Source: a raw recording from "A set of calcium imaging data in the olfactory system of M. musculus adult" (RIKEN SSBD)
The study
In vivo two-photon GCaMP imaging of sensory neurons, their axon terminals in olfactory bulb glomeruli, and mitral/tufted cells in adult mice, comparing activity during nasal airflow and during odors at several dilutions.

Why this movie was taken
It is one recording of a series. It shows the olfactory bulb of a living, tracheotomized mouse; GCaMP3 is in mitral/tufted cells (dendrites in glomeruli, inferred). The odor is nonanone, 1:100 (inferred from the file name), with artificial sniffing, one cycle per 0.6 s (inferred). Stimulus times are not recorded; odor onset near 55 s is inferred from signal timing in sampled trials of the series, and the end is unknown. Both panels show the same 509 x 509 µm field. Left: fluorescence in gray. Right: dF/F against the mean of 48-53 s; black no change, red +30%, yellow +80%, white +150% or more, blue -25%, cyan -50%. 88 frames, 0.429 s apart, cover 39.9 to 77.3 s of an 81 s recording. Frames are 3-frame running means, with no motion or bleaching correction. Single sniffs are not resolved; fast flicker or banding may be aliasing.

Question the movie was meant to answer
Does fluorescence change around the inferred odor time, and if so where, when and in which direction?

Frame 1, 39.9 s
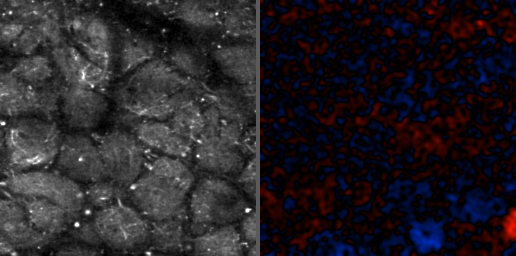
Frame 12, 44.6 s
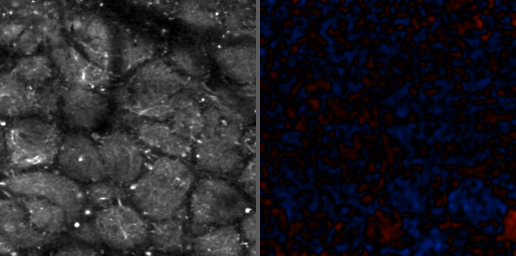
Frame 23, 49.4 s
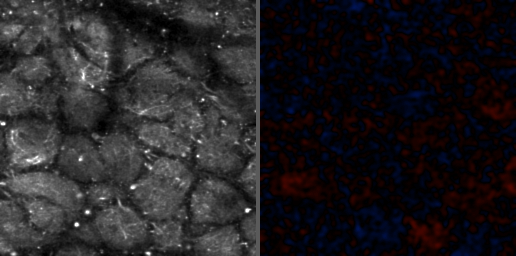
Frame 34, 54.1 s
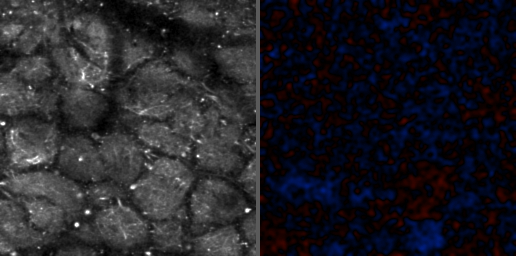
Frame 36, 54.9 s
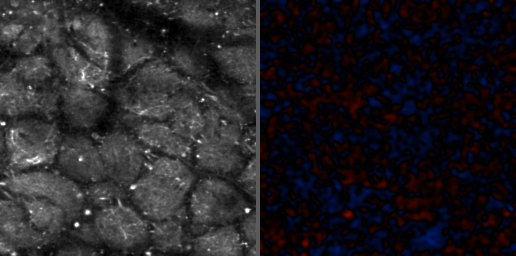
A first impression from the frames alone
The unit that relaxed slowly from trial start also gives the largest first-frame and fastest-fading odor response. The side-edge patch that drained from about +20% between 40 and 48 s appears to occupy the same place as the unit that reaches the display limit at 55.8 s and is near reference by 58.4 s. The notes treat these separately. One strongly adapting input could explain both if airflow drove the first decay and odor the second. Some sensory neurons respond to both odor and airflow pressure, so this may be a dual-sensitive, fast-adapting glomerulus.

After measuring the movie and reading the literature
Glomerulus with pre-odor decay gives briefest odor burst
In one mouse's smell center, one small input unit at the image edge starts above baseline and fades before the odor, then gives the strongest immediate odor response and is back near baseline within about 3 seconds, in both of two recordings; why is untested.

The cause could not be tested here. No airflow-only, clean-air or lower-dose recording of this field was available, the first 40 s are missing, and stimulus times are not recorded. What follows concerns one glomerulus-like unit, cut by the image edge, in two trials from one field.

In both trials this unit is elevated when the clip opens and falls before the odor. At odor onset it gives the strongest response, then returns to baseline by 58.4 s. The early and peak areas overlap almost completely. Because my first outline was drawn from the response itself, I repeated the test with a fixed window against every same-size window elsewhere. None of 53,702 overlapping windows (about 195 independent) matched the unit in early elevation, first-frame response or, among responders, loss by frame 44, in either trial. The unit keeps 2% and -3% of its peak; the lowest other responder keeps 32%. From the fourth odor frame, other places are brighter. In very small patches the trial-5 onset lead is narrow.

Motion, shading at neighboring edge strips and display clipping do not explain this. Three-frame averaging blurs the timing but treats all units alike. The excerpt does matter: it cannot show whether the decline began at trial start or is the tail of something earlier.

Strong adaptation of a highly sensitive input at 1:100 is the likeliest account of the brief odor response. PMC8059884 shows stronger adaptation in the most sensitive glomerulus at high concentration, though it gives 2-hexanone, also a ketone, as an example with little such effect. Inhibition within the bulb remains possible.

The early decline is less clear. Its time constant varies from 2 to 14 s with the frames fitted, so I withdraw an earlier argument about when it began, and a comparison with the odor fade rate proves little. Airflow responses occur in about half of glomeruli, yet only this unit declines. Residual nonanone would favor a single sensitive unit, but the level after the odor is the lowest, not raised. Early elevation does not predict fading among the other responders (rho 0.07 and -0.16), so two unrelated properties of one glomerulus remain possible.

The likely source paper, Iwata et al. 2017, could not be read. Odor adaptation and glomerulus-specific airflow drive are both in print. Left as new is their possible coincidence in one unit, a lead that needs an airflow step without odor and the field moved to include the whole glomerulus.

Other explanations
1) Dual odor/airflow-sensitive, fast-adapting glomerulus (first reader): about 15%. FOR: airflow responses reported in about 50% of glomeruli; decay recurs in both trials. AGAINST: no other window shows it, though airflow would be expected to drive many; airflow timing unknown. The difference between early decay and odor fade rates does not count firmly either way, because the early constant ranges from 2 to 14 s with fit window.
2) Inhibition inside the bulb cuts the odor response short: about 25% for the fading. FOR: neighboring lower units go below baseline during odor; PMC11908152 models high-affinity inputs as prone to inhibition. AGAINST: PMC8059884 finds calcium suppression nearly always with glutamate suppression. Does not explain the early decay.
3) Two unrelated properties of one glomerulus: about 25%. Early elevation does not predict fading elsewhere: rho 0.02 and -0.06, 0.07 and -0.16 on non-overlapping windows, p 0.59 and 0.19.
4) Bleaching: <5%. Gray level 0.174 at the end of trial 5, 0.253 at the start of trial 6; assumes the numbers give recording order.
5) Motion, edge shading, display: <3%.
6) Spontaneous fluctuation: about 5%. Same sign, size and time in 2 of 2 trials, but only two.
Rivals 2 and 3 overlap with the others and need not sum to 100%.

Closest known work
NEAREST: PMC8059884 (opened in part): glutamate signals at mitral/tufted tufts; adaptation is stronger at the highest concentration, and the most sensitive glomerulus in one example adapts more. Same: strong, adapting response in a strongly driven glomerulus. Differs: glutamate, other odors, no pre-odor decay. What is left as new: only the coincidence of a pre-odor decay and the fastest fade in one glomerulus.
PMC13116878 (opened in part): glomerulus-specific basal activity, partly airflow-driven; cites airflow responses in about 50% of glomeruli. Differs: steady basal level, no link to odor adaptation.
PMC4585128 (opened in part): peripheral habituation after 30 s odor; cites Lecoq 2009 for fast peripheral adaptation. Differs: wide-field, no pre-odor event.
PMC8474650 (opened in part): mitral/tufted output adapts more than input. Differs: repeated pulses.
PMC11908152 (opened in part): high-affinity inputs and inhibition. Differs: concentration curves, explicitly not rapid adaptation.
PMC12506969 (passages only): airflow discrimination and bulb interneurons.
Not openable: Lecoq 2009 PMC6666444, PMC6596515, PMC2227320.

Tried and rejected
Edge shading, motion, display limit, bleaching. Selection by my own ROI: repeated with a geometry-only window, result held. Three-frame averaging: it blurs onset and fade by about 1.3 s but is applied equally to every window, cannot make a 10 s decay, and cannot shorten one unit's response alone; unmixing it is stable to baseline choice. The excerpt starting at 39.9 s could make the tail of any earlier event look like a trial-start decay, so 'from trial start' is not established. The 48-53 s reference lies on the falling baseline, more so in trial 5, so the below-reference level after odor is partly drift. Single optical plane: the rest of the unit lies outside the field. Back-extrapolation of onset: withdrawn. Early decay predicts fading across responders: not found. First segmentation script failed, rerun in a check.

